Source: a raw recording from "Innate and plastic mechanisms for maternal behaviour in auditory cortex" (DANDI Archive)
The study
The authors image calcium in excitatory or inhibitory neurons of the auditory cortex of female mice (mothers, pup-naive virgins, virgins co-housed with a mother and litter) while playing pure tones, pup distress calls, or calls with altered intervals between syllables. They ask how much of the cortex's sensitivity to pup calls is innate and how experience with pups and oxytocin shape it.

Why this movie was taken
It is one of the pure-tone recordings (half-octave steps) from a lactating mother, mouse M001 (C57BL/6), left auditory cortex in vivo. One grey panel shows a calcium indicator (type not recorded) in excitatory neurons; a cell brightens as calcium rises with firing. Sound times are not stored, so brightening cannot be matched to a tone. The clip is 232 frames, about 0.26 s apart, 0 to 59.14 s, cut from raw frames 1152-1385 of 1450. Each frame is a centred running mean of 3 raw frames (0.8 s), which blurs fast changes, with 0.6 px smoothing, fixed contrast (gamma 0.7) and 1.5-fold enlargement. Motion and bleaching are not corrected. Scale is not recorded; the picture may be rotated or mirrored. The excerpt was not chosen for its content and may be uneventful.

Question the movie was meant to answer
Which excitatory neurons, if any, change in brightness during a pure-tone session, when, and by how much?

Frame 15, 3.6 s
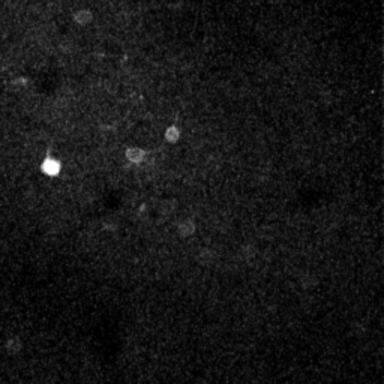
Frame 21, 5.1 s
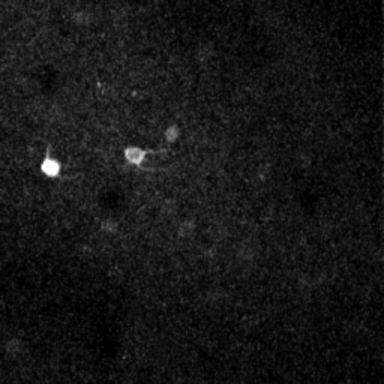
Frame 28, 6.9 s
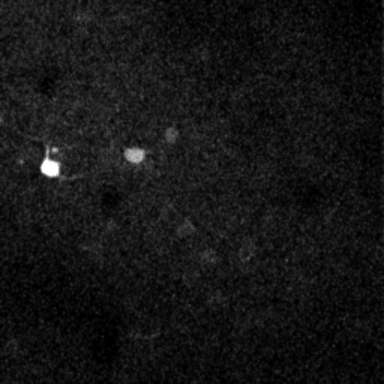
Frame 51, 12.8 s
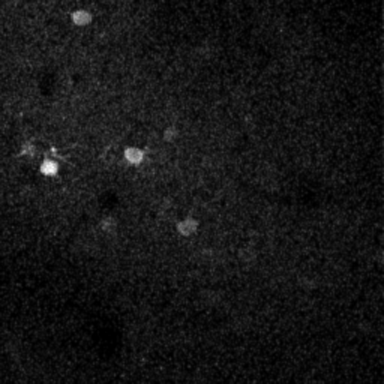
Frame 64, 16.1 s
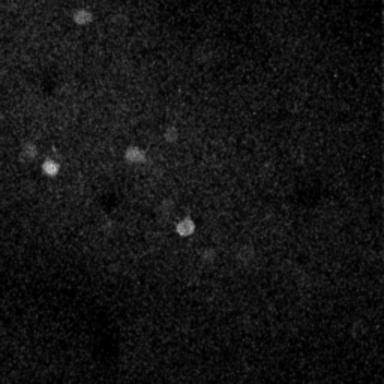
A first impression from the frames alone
The same small process lights just before three of the middle neuron's onsets. Frames: a compact structure at one fixed place below the middle neuron glows near 3.3, 18.2 and 48.9-50.2 s. Each time the middle neuron changes from a diffuse patch to a ring within about a second. At 18.2-18.4 s the middle neuron also shows a thin descending process pointing roughly toward it. The notes mention these events separately but do not treat them as one recurring lead. Inference: it may be a dendritic segment of the middle neuron whose calcium rises before the soma's (local synaptic input or a dendritic event), or an axon of a cell that shares or supplies its drive. It is not obligatory, because the 34.5 s burst shows no clear glow there. Three coincidences in a cell that fires often could be chance, and the 0.8 s averaging blurs the lead.

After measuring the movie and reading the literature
A speck lights before a neighbouring neuron brightens
In one minute from one mouse's auditory cortex, a tiny fixed structure lit up three times, each time shortly before a nearby neuron brightened, but a distant cell lit with it all three times and chance is not excluded, so the speck cannot be called that neuron's trigger.

What cannot be tested comes first: sound times are not stored, the other raw frames are unavailable, and no stack shows which cell the spot belongs to. Cause and mechanism are therefore untested.

The first reader did see a real structure. It lights three times in the minute, fixed in place to 0.6 px, with peaks 6.6 to 12 robust SD above baseline. By half-rise the middle neuron follows in 3 of 3, after 1.07, 0.61 and 1.17 s. Averaging spreads any rise one frame ahead in both traces, so it cannot create leads 1 and 3, but lead 2 is only one frame by first detection.

Is the order more than chance? Weakly. A hand-made list of nine onsets gives p=0.0045 to 0.02 in a window set after looking, while the lag correlation gives p=0.094. A fixed onset rule gives 3 of 3 only at its loosest threshold (p=0.014) and 2 of 3 at three stricter ones; with seven somata tested this does not survive correction.

Does the spot belong to the middle neuron? The evidence leans against it. At least six listed middle rises lack the spot, including the largest at 5.6 s, when the right-hand dendrite lights but the spot has faded. A descending process is visible in only 1 of 3 events. A process of another, lower-left cell also points to the region.

The strongest result is elsewhere. A dim soma about 188 px away rises with the spot in 3 of 3; chosen from any two events it reappears in the third with z 10.0, 6.4 and 5.7, and no shifted spot trace matched the far-field correlation (0 of 51). A far neurite joins in 2 of 3 and misses event 2. This is one soma and one neurite, not a whole-field event: neuropil is flat at the three times, and a field-wide flash at 22.8 s leaves the spot dark. The spot may share drive with that soma or be its neurite; neither was shown. No stimulus rhythm was recovered (p=0.086).

Two same-mouse movies probably overlap the same vessels at another depth and show no spot event, which is a weak null.

The source paper could not be opened and its record is silent. The nearest opened study traced dendrites in mouse auditory cortex to their somata, which this clip cannot do. I keep the narrow claim: in one clip, a spot led one neuron's rises three times, and a private dendritic trigger is unlikely (6%).

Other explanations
(1) Chance order between an independently active neurite and a frequently active neuron, about 30%. For: only 3 events, post hoc window, lag p 0.094, rule-based 2 of 3 at three of four thresholds. Against: 3 of 3 by half-rise.
(2) Dendritic segment of the middle neuron, calcium first, about 10%. For: faint descending process near 18 s. Against: seen in 1 of 3 events, line SD 9.3 vs controls 6.0-7.9; spot returns to baseline as the soma reaches its maximum at 5.6 s and is dark in at least six other rises, while the right-hand dendrite lights at 5.6 s; 188 px partner in 3 of 3.
(3) Neurite of the lower-left dim cell, about 5%. For: a process runs that way at 5.4-5.6 s and in rec_15980648. Against: soma not locked to the spot, p 0.60.
(4) Neurite of the far dim soma itself: included in the leading reading; it fits 3 of 3 co-activity, but no connecting process is visible.
(5) Focus or motion artefact, about 3%. Lateral shifts are subpixel and position is fixed; axial motion has no separate measurement.
(6) Averaging: the 3-frame mean spreads a rise one frame (0.26 s) forwards in both traces. It cannot create the spot or leads 1 and 3, but could create a one-frame lead at event 2. Slow accumulation in a soma can also exaggerate the lead.
(7) Axon driving the middle neuron, about 2%: 0.6-1.2 s is much longer than synaptic delay (established knowledge).

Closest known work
Nearest opened: PMC9233502 (passages), tuft and basal dendrite calcium of L2/3 cells in mouse auditory cortex. Same: tissue, sound-evoked dendritic calcium. Differs: dendrites were traced to somata, mice anaesthetised; no dendrite-first order in the passages read.
PMC6974354 (passages): V1 layer 5; nearly all tuft events appear in the soma, about 40% of somatic events fade before distal tuft. Same: soma events without dendrite events. Differs: area, layer, identified cells, no lead of about 1 s.
PMC6664352 (passages): review; source of calcium in one compartment is hard to infer, boutons report presynaptic spikes. Same caveat; no such event sequence.
PMC8057817 (passages): cells of awake mouse auditory cortex respond at sound onset, offset or both. Same: staggered timing can arise around a sound; differs in known sound times and somata only.
PMC6737089: not opened, title and abstract only, neuronal avalanches in A1.
What is left as new: only this one instance of order in one clip, three times.

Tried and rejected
Stimulus period from 25 onsets: not significant, p=0.086. Descending line as proof of continuity: 1 of 3 events. Field-wide network event: neuropil flat at all three, and the field-wide flash at 22.8 s has no spot event. My first call of the distant set as a scattered population event was narrowed to 1 soma in 3 of 3 and 1 neurite in 2 of 3; a few small pixels also passed some held-out splits, for example (51,48) at z 4.0, 5.0 and 3.7, near threshold and not verified by eye. Overlapping movies: 0 of 2, weak null. Event-triggered average over 1450 raw frames: cannot be run here.

